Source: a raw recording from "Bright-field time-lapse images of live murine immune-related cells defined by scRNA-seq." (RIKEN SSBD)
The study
The depositors filmed single live mouse cells in bright field, then isolated each with an automated cell picker and assigned its type by single-cell RNA sequencing. One set covers three cell lines (T cell, leukemia, hematopoietic progenitor); the other covers primary blood mononuclear cells (CD4+ T, CD8+ T and B cells).

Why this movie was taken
It is one of many recordings pairing a cell's label-free appearance over time with its sequenced type; this cell was typed as a primary CD4+ T cell. No treatment, stimulus or control is recorded; medium, temperature and substrate are unknown. Single panel, greyscale transmitted light, 20x objective, one focal plane. There is no reporter: brightness is optical contrast and depends on focus. 30 frames, 1 min apart, 0 to 29 min. The field is 32 x 32 µm, enlarged 4x from 0.32 µm pixels (0.08 µm per pixel as shown), with fixed contrast and no frames dropped or averaged. The crop appears re-centred on the cell in each frame (inferred), so travel across the dish cannot be read, and neighbours or debris may shift. Any other cell in view is of unknown type.

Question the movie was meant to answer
What do the shape, outline and optical texture of this cell look like over about half an hour, and do they change?

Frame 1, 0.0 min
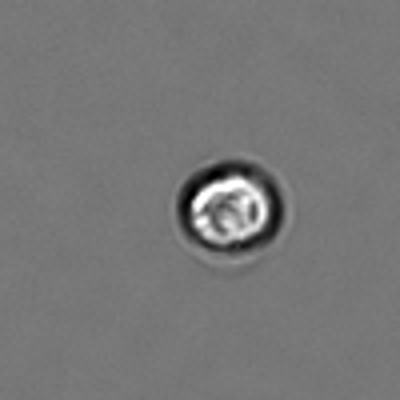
A mouse CD4+ T cell, typed afterwards by sequencing, sits alone and nearly round, the form a circulating lymphocyte takes when it is not crawling. Such cells are known to be mostly nucleus, wrapped in a thin cytoplasm with few mitochondria. A cortex of actin and myosin under the membrane, tied to it by ezrin-family proteins, keeps the cell rounded and carries short microvilli too fine to resolve here. When chemokine, adhesion or antigen-receptor signals arrive, the cortex is remodelled within minutes: actin pushes out a leading edge and myosin contracts a tail called the uropod. With no stimulus recorded, this movie probes what the cell does by itself over half an hour.

At the start the cell is about 8 µm across including its dark refractive rim, which fits a small, probably resting lymphocyte rather than an enlarged blast. The rim is continuous and slightly oval, with no lamellipodium, uropod or large bleb, so the cell shows no front-rear polarity and has not spread. Its strong refraction and sharp border suggest an intact membrane, though one frame cannot prove viability. The mottled interior probably combines nuclear chromatin with organelles crowded around it, but without a label, and with texture depending on focus, I cannot assign individual patches.

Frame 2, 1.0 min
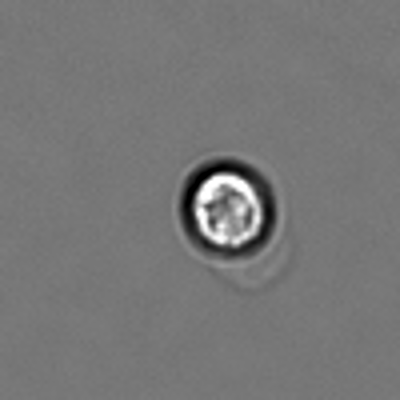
The T cell stays round and unpolarised, and is probably loose enough on its substrate to shift or roll. A very pale disc has appeared at one side, reaching 3 to 4 µm past the rim, but it makes a poor protrusion. Its edge is sharp and follows a circle of about 3.5 µm radius, close to the cell's own, while its contrast is under a tenth of the rim's. A second, weak image of the same cell, displaced about 3.7 µm, would look like this if the frame blends two exposures.

A lamellipodium, in which Rac drives Arp2/3 to build branched actin, would more often be irregular at its edge. A pressure-driven bleb would have to reach cell size within a minute, and a neighbour slipping out from beneath is also possible. I therefore would not say that the T cell has broken its symmetry.

The main body is rounder and its long axis has turned, and the inner texture has rearranged. A rolling cell, whose nucleus and organelles turn past the focal plane, explains both better than spreading, though focus could contribute.

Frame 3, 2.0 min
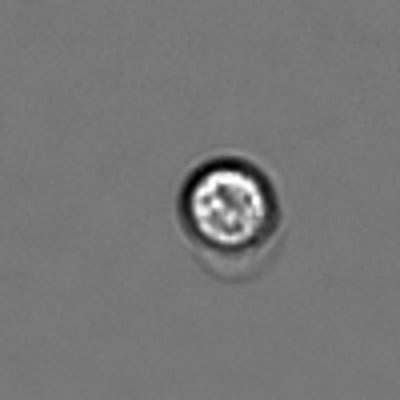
The T cell keeps its round, unpolarised body, with no sign of a front or a uropod. The pale disc beside it keeps a radius of about 3.5 µm, but its centre now lies 2.5 µm from the cell's instead of 3.7 and has turned some 20 degrees around it. A disc that moves without changing size behaves like a displaced image of a whole round cell, or a separate cell, rather than an actin edge that assembles on one part and withdraws on another. If it is the same cell seen twice, the T cell was shifted by a different amount between the two exposures, as drifting, rolling or a stage movement would do.

On one flank the rim bulges into a blunt corner. Cytoplasm gathered by local cortical contraction could make it, as could the edge of the disc crossing the rim, and I cannot separate these. The interior texture has changed again, which still fits rolling, with focus as an alternative.

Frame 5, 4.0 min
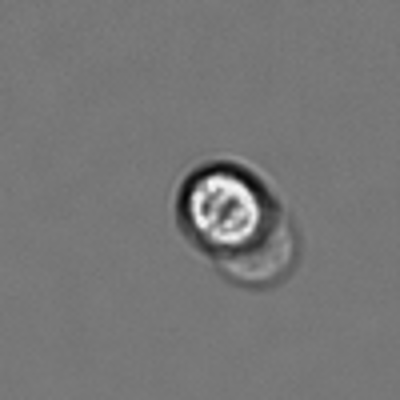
The T cell shows no dependable polarity over these two minutes; its body is only drawn into a slight oval by 4 min. Local contraction of the actin-myosin cortex could do that, as could a rolling cell presenting a different profile.

The pale disc gains contrast, from about an eighth to a fifth of the rim's, and its centre moves from about 2.5 to 4.2 µm from the cell's while swinging some 30 degrees. Its radius stays near 3.3 to 3.5 µm throughout. A lobe being filled with cytoplasm should change its size or the shape of its base as it thickens, so steady size with rising contrast fits better with a second image of the cell that is weighing more in each frame. A neighbouring cell coming into focus could look similar.

The blunt corner on the flank lies where the disc's edge meets the rim, so it need not mark a site where the cell was building a front. No uropod has formed.

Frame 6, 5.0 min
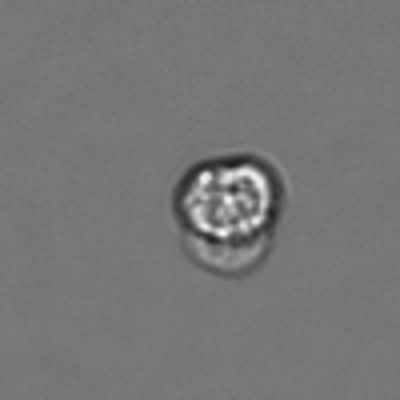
The T cell's own body now changes shape: within a minute it becomes broadest across its former long axis, about 9 µm, and flattens on one side with a slight notch in the bright interior. Turning a rigid round cell within the plane could not do this. Local actomyosin contraction would draw in part of the surface and push the rest outward, and a folded nucleus could make the notch; a cell rolled onto its side is also possible. This is not a uropod, and no leading edge accompanies it.

The pale disc swings back by some 35 degrees and overlaps the body more deeply. Because it still behaves like a second, weaker image of a moved cell, its swing is not evidence that actin assembly has travelled along the edge.

The bright interior is wider and more finely mottled and the dark rim weaker. The cell may have flattened, but a focus shift, or the overlay of a second image, would also weaken the rim.

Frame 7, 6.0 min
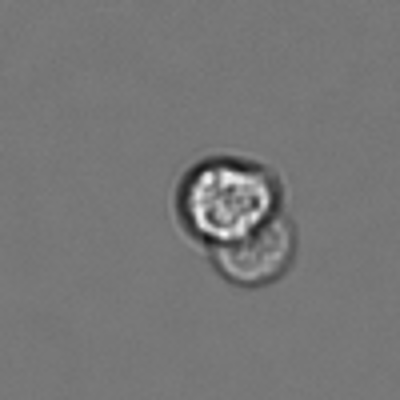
The T cell's body becomes rounder again, so its flattening at 5 min was brief, as cortical recoil or a roll back would produce. It still shows no front or tail.

The pale disc has moved out again and turned about 30 degrees, which makes it look like a distinct compartment. Its edge remains a circle of about 3.5 µm radius centred 3.4 µm from the cell's centre, and the notches lie simply where two round outlines cross. Its border now carries some 40 percent of the contrast of the cell's rim, while the rim has weakened by about a third since 1 min. A lobe filling with cytoplasm need not dim the rest of the cell; two exposures of one moving cell, blended in changing proportion, would make one outline strengthen as the other fades. The inner mottle would then be the cell's own chromatin and organelles seen a second time.

A second cell lying beside the first remains possible, but a bleb or lamellipodium now seems unlikely.

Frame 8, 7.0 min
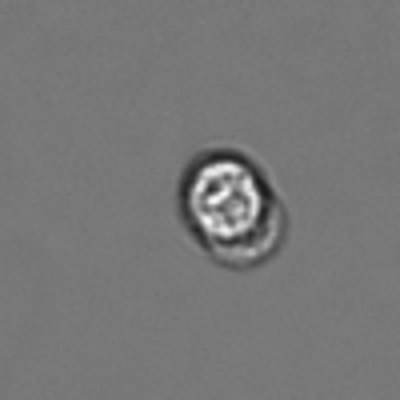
The T cell stays close to round, slightly lengthened toward the pale disc, and nothing shows that it has pulled a protrusion in. The disc's centre moves from about 3.4 to 2.3 µm from the cell's, so less of it shows and the notches nearly close, but its radius remains about 3.6 µm. Bleb retraction, in which cortex reassembles under bare membrane and contracts, should shrink the bleb itself; here a disc of constant size merely overlaps more deeply.

If the disc is a second image of this cell, the T cell was simply displaced less between the two exposures this time. A cell-sized neighbour sliding further beneath would hide the same part, and the straight flanks between the outlines do not separate these readings.

The interior has rearranged again. In a small lymphocyte filled mostly by its nucleus, rolling would bring different chromatin and organelles into focus within a minute, and overlay adds to the pattern.

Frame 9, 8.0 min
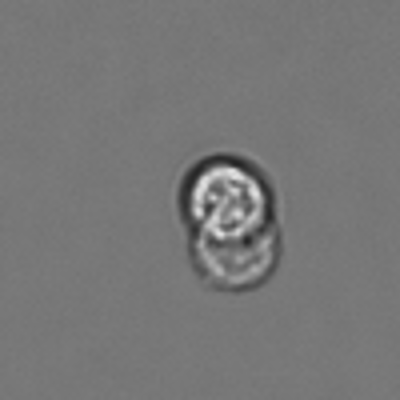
The T cell itself remains a nearly round, unpolarised lymphocyte; what looks like a partner is most likely the same cell recorded twice. The pale disc has separated again, to about 3.8 µm between centres, with its own dark border, bright inner band and mottled contents, about 7 µm across. These are the features of a whole T cell, not of a bleb or lamellipodium.

Three observations favour one cell over two. The disc has strengthened steadily, to nearly half the rim's contrast, while the rim has weakened by a third, and the background has grown smoother by about a quarter, as happens when two exposures are averaged. The disc's outline is sharp however pale it is, so it is not simply out of focus. And if two cells were present and displaced between exposures, more than two outlines should appear.

A leaky or unusually flat neighbour held by weak adhesion is therefore less likely, though not excluded. On this reading the T cell is loosely held and moves a few micrometres between exposures, usually toward the same side.

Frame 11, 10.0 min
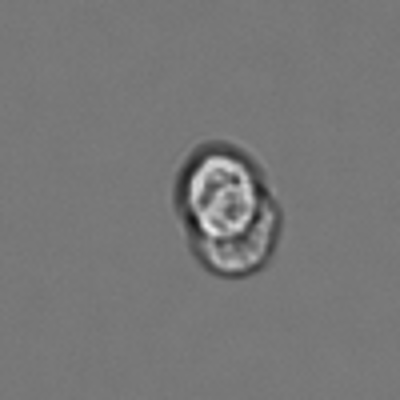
The T cell's bright interior is drawn from nearly round into an oval about 6.5 by 5 µm by 10 min. Cortical contraction could elongate it, but so could rolling that shows the cell from another side, since the rim at its free pole has also softened. No leading edge or uropod accompanies the change.

The pale disc moves closer by 9 min and out again by 10 min, with centres about 2.9 and then 3.7 µm apart, and its exposed part now forms a crescent partway up one flank. A curved line crosses the T cell's interior about where the hidden edge of the disc would lie, so both outlines can be seen through each other, as two superimposed images, or two transparent cells, would show. A thick protrusion of this cell would not be expected to continue as a circle through its interior.

The disc's border now has about two thirds of the rim's contrast. That gain does not show that it has filled or thickened, because the rim has weakened to match.

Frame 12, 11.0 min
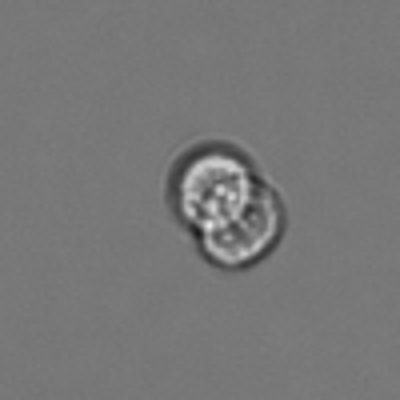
The T cell's bright interior shortens and rounds up at its free pole, so the elongation at 10 min was brief and need not mean lasting polarity. Elastic recoil of the cortex, or further rolling, would do this within a minute.

The two overlapping outlines now look alike. The formerly pale one has a strong dark rim, a continuous bright inner band and dark patches with small bright spots inside, and its rim is nearly as dark as the T cell's, which has faded to about half its early strength. Equal brightening and fading of two cell-sized outlines is what nearly even blending of two exposures of one cell would give. An intact neighbour reaching the same focal height could also look similar, but it would not smooth the background, which has lost about a quarter of its grain.

A sharp notch marks where the outlines cross on one flank. The curved line is gone from the interior, which would follow if the cell was displaced differently this time; a constricted single cell now seems unlikely.

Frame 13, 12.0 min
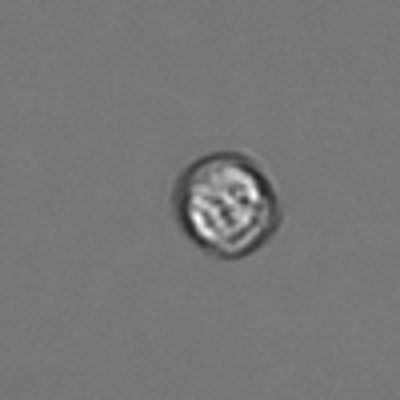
The two outlines collapse into one nearly round T cell, so this minute probably shows the cell holding still rather than swallowing a lobe. The overall length falls from about 12 to 9.5 µm and both notches close. Nothing is left alongside, which argues against a neighbour that simply detached.

On the side where the second outline lay, a thin edge runs parallel to the bright interior about 1 µm outside it, and parallel bands cross the interior. Both fit two images of one cell displaced by only about 1 µm, which doubles every border and organelle. Retraction of a thick lobe by actomyosin, leaving a folded surface, could double an edge too, as could two cells stacked along the line of sight, but the first would not explain the earlier constant-sized disc and the second is an unlikely perfect alignment.

The T cell therefore probably reaches this point much as it began: small, round and without a front, its membrane border still well defined.

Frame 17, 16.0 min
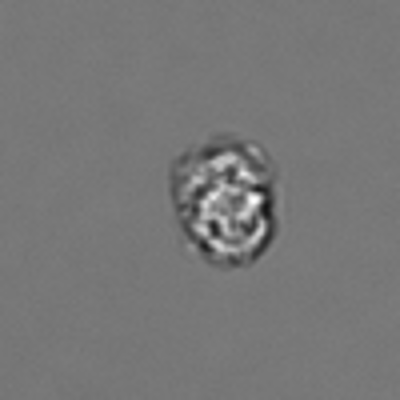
The T cell first appears as one smooth sphere, then within a single minute its surface becomes ragged and active. By 13 min the second edge is a crescent, and by 14 min it has gone, leaving an outline about 8 to 8.5 µm across with a strong rim. The two blended images probably coincide here, so this is the clearest view of the cell: even cortical tension, no bleb and no front.

Between 14 and 15 min the outline roughens on several sides and a pale knob appears at one pole. By 16 min a broader pale shoulder and a small lobe have replaced it. A displaced second image can lengthen the outline, to about 10 to 11 µm here, but it cannot make a smooth border ragged all round, so the surface itself has changed. Blebs or actin ruffles are likely, probably from uneven cortical contraction against a weakly held membrane.

The ring-like half and notch at 16 min may be overlapping outlines rather than cell parts. Early apoptosis is possible, but a living T cell can ruffle too, and two frames cannot decide.

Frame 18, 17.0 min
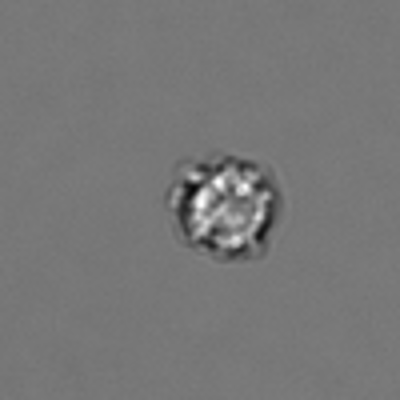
The T cell's surface stays active on a small scale while its outline becomes nearly round again. Several small knobs, each about 1 µm, sit around it: two side by side on one flank and a fainter one roughly opposite. Small blebs would form like this where pressure lifts membrane that is weakly tied to the cortex; short actin ruffles could look similar.

The broad shoulder, notch and ring-like half of 16 min have gone, and the length falls from about 10.5 to 9 µm. Actomyosin may have drawn in a large bulge, but the two blended exposures of the cell may also just coincide better in this frame, so the shortening alone does not prove contraction. The bright bar across the interior could be a nuclear fold or a border from the second image.

Knobs on many sides have now lasted three frames, so the change is not a flicker. Early apoptosis remains possible, but the body has not clearly shrunk from about 8 µm and its rim is still strongly refractile, which suggests an intact membrane.

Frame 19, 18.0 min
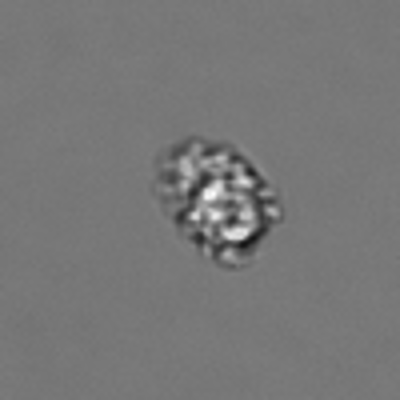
The T cell blebs more strongly, with protrusions on more of its surface. A rounded bleb about 2.5 µm wide grows near the faint knob opposite the earlier pair, and two small knobs stand on a previously smoother flank. Where membrane comes off the cortex, cortical myosin can squeeze cytoplasm into the weak site within seconds, which would explain growth at several places in one minute.

A broad, pale, mottled lobe replaces the paired knobs, and the overall length rises to about 11 to 11.5 µm. It may be a large bleb into which organelles have moved. It may equally be a second image of the cell displaced by a few micrometres, since the frame still seems to blend two exposures, so I would not conclude that the whole cell swells or that contents leave its centre.

The bright interior looks smaller and has lost its crossing bar, through displacement of contents, tilt or overlay. Four frames of changing blebs keep early apoptosis possible without showing shrinkage.

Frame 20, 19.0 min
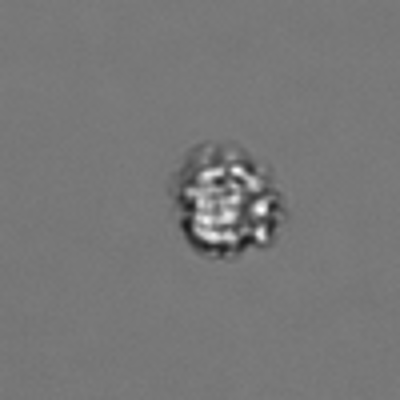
The T cell goes on renewing small blebs, and its outline becomes more compact. The rounded bleb of the last minute almost disappears. Blebs elsewhere retract over about one to two minutes once actin reassembles beneath the bare membrane and myosin pulls it in (PMC4632591), and that probably happens here.

Two knobs on the opposite flank persist or have been replaced by a similar pair, now brighter, more widely spaced and darkly bordered. Blebs filling and turning with the cell would do this, as would new ones, so loss on one side and gain on another fits local control by the cortex.

The broad mottled lobe has become a pale cap reaching less than 2 µm, and the length falls to about 9.5 µm. Because a pale copy of the whole cell may still be laid over it, a smaller offset between the two images could account for the cap, the shorter length and the longer bright interior without any contraction of the cell as a whole. No net shrinkage is clear, so apoptosis remains only a possibility.

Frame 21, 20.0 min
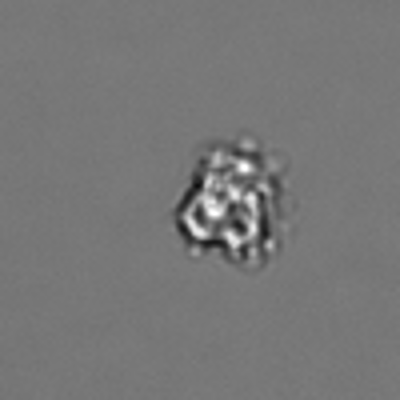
The T cell loses its rounded form and becomes angular, so its cortex is probably pulling unevenly around the whole cell rather than only failing at separate blebs. Two flanks have straightened, and the edge between two blunt corners curves inward along a strong, continuous rim. Pressure alone would round this surface, so local actomyosin contraction, or membrane anchored at the corners, is likely.

The paired knobs on one flank have given way to a nearly straight edge. Small, mostly faint knobs of about 1 µm or less stand at both ends of the cell, suggesting that blebs are being replaced at new sites, although turning could move some of them. The pale cap has become a narrower, mottled projection with a bright spot.

The interior has broken into bright strips and dark patches. Nuclear folding or displaced organelles could do this, as could early apoptotic fragmentation, tilt, or the overlay of two exposures. Sustained blebbing makes apoptosis worth more weight, but the length, about 10 µm and easily inflated by that overlay, says nothing clear about shrinkage.

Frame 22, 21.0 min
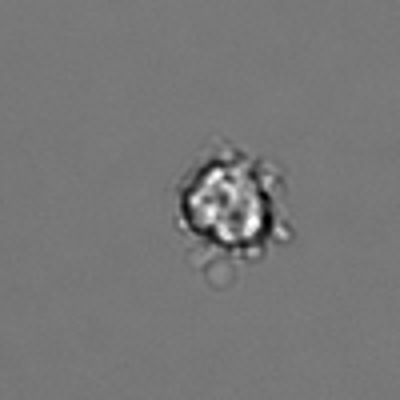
The T cell contracts into a compact, strongly refractile body and puts out a different kind of protrusion: a pale, almost spherical blister. The angular outline and mottled projection of 20 min are largely drawn in, leaving a body about 7 µm across, probably through cortical actomyosin contraction. Small knobs still ring it, some standing slightly off the rim, so they may be narrow-necked blebs or fragments beginning to separate.

The blister, about 2.5 µm wide, lies near the flank that curved inward a minute ago. Its smooth edge and featureless interior suggest membrane lifted by dilute fluid, without organelles, though its near-transparency may be exaggerated if it was present in only one of two blended exposures. A faint strand may tether it to the cell, but a drifting vesicle is possible.

The body is now smaller than the 8 µm sphere at 14 min, although tilt or focus could contribute. Together with sustained blebbing, this makes apoptosis more likely, but the strong rim argues against wholesale rupture.

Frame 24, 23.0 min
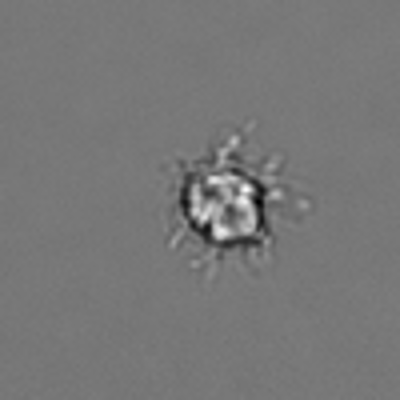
The T cell turns from mainly round blebs to thin, radiating processes, which suggests a new phase of surface disassembly. By 22 min the pale blister has shrunk from about 2.5 to 1.6 µm and hangs on a beaded stalk, which favours a bleb of this cell over a drifting vesicle, and the first faint spikes show at one pole. By 23 min the blister has gone, by retraction, rupture or release. A string of beads has appeared on another flank, and fine spikes of about 2 to 4 µm now stand around most of the rim; one bead lies apart from it.

In other dying T cells, thin membrane strings called apoptopodia form only after blebbing has begun and help separate the blebs into fragments (PMC4490561), and that may be happening here. Beaded strings, however, are described there for monocytes and not normally for Jurkat T cells, so the fit is imperfect. Actin filopodia, or retraction fibres left on the substrate as the body contracts, could look similar.

The body narrows slightly, to about 6.5 to 7 µm, and grows more angular. Apoptosis is now my leading explanation, though unproven without a marker; the mostly intact, refractile rim still argues against wholesale lysis.

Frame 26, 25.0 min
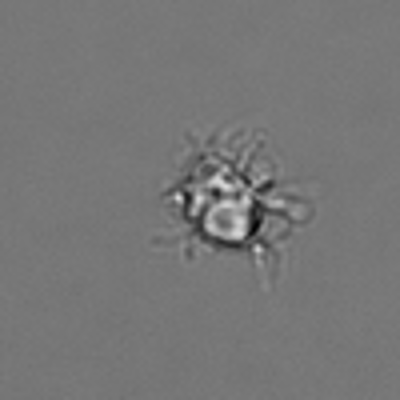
The T cell goes on dismantling its surface and now seems to be dividing into compartments. By 24 min a thick process reaches about 3 to 4 µm from one flank. By 25 min it ends in a clear bulb about 2 µm wide, and thin-walled, near-empty loops stand on either side of it. Fluid inflating membrane that has lost its cortical support would explain this, and blebs carried on stalks fit apoptotic fragmentation. Round blebs have therefore joined the thin spikes.

The interior sorts into a smooth, ring-like compartment about 3.7 µm across, already hinted at 23 min, and a patchier remainder. The compartment could be a condensing nucleus or a forming apoptotic body; without a DNA marker I cannot choose. The rim stays strong beside it but thins and breaks up around the patchy part, from flattening, focus or local membrane failure. No large fragment has separated, and ruffling in a stressed but living cell remains possible.

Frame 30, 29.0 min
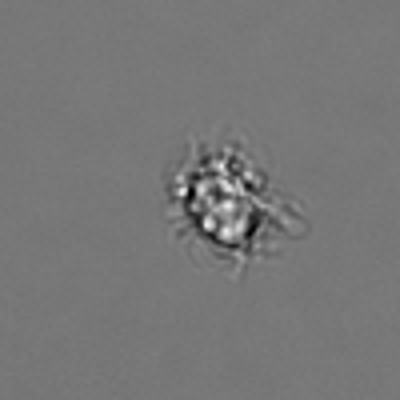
The T cell ends the recording still fraying at its surface, but its large-scale shape changes have slowed. The smooth ring-like compartment breaks into bars and patches by 26 min, then into distinct bright spots of about 1 µm. Its loss weakens my suggestion of a stable condensing nucleus or forming apoptotic body. Nuclear fragmentation could produce the spots, as could clustered organelles, vacuoles or a focus shift.

From 26 min the main interior pattern and body orientation largely hold, so the cell may be anchored by its processes or its cortex may be losing contractile power. The long process stays on the same flank, its tip reshaping between a narrow strand and a loop or bulb. Elsewhere spikes generally shorten, while beads of about 1 µm gather along the patchier end, as fragmenting membrane would do.

The body remains about 6 to 7 µm across, with no lytic swelling and its rim strong on one side. Apoptosis still fits best, but without a marker, a stressed living cell is not excluded.

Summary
A small lymphocyte holds its shape through an actin–myosin cortex tied to the membrane. Local actin growth pushes the surface out, weak cortical attachment lets pressure form blebs, and myosin pulls the surface back. This CD4+ T cell begins as a refractile, nearly round body about 8 µm across (0 min) and probably stays round and unpolarised until 14 min, apart from brief ovals and flattening. The pale, cell-sized disc beside it from 1 to 11 min is most likely a second image of the same cell, because the frames appear to blend two exposures; no lasting front or uropod forms. The outlines merge at 12 min and give a smooth sphere at 14 min.

At 15 min the surface turns ragged, and small blebs come and go on many sides through about 20 min. The body is compact by 21 min, and thin spikes and beads surround it by 23 min. At 29 min a 6 to 7 µm body remains, with spots inside and a long looped process. This order fits apoptosis best, but no marker confirms it.

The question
The movie partly answers the question. The appearance clearly changes: the outline is smooth and nearly round at 0 and 14 min, ragged with knobs from 15 to 20 min, and bears spikes and beads at 29 min. The two compartments at 6 to 11 min should not be counted as a change of cell shape. The texture goes from a bright, mottled interior inside a continuous dark rim to separate bright spots inside an interrupted rim, although focus, rolling and overlay affect it. Changes of length between 15 and 20 min are uncertain for the same reason. The cause is not answered: these frames cannot prove death. Three other CD4+ T cells from the same collection stayed round and smooth for their half hour, so the late appearance is not typical of the cell type and may reflect stress or death.

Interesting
1. The pale disc keeps a radius near 3.5 µm while its distance from the cell varies from about 2 to 4 µm. From 1 to 11 min its rim strengthens about fivefold as the cell's rim falls by half, and the background loses about a quarter of its grain, as averaging two exposures would do. Two other cells in the collection show the same pairing. I am fairly confident of an overlay, though an exact copy of the cell could not be recovered. The unprocessed exposures would settle it, and two membrane dyes with z-stacks would exclude a neighbour.

2. Surface raggedness starts within a minute of the cell being a smooth sphere (14 to 15 min). A sudden rise in cortical contraction, perhaps from caspase-activated ROCK1, could cause it. I am confident of the change, moderately of apoptosis, and much less of ROCK1. In apoptotic cell lines mRNA decays early, before phosphatidylserine exposure (PMC4862650), yet this cell was later typed by its RNA, so death may not have gone far or may not explain everything. Annexin V, a caspase-3/7 reporter and a membrane-impermeant DNA dye would test for death; ROCK or caspase inhibitors would test the mechanism, with unilluminated controls for light stress.

3. Spikes and beads appear about seven to eight minutes after the raggedness starts. They could be apoptopodia, filopodia or retraction fibres; I favour apoptopodia with low confidence, because PANX1 restrains them in T cells (PMC4490561), and Jurkat T cells lacking ROCK1 rarely made them after Fas stimulation unless PANX1 was blocked (PMC10858176). Actin and membrane labels, non-adhesive dishes and PANX1 inhibition would help.

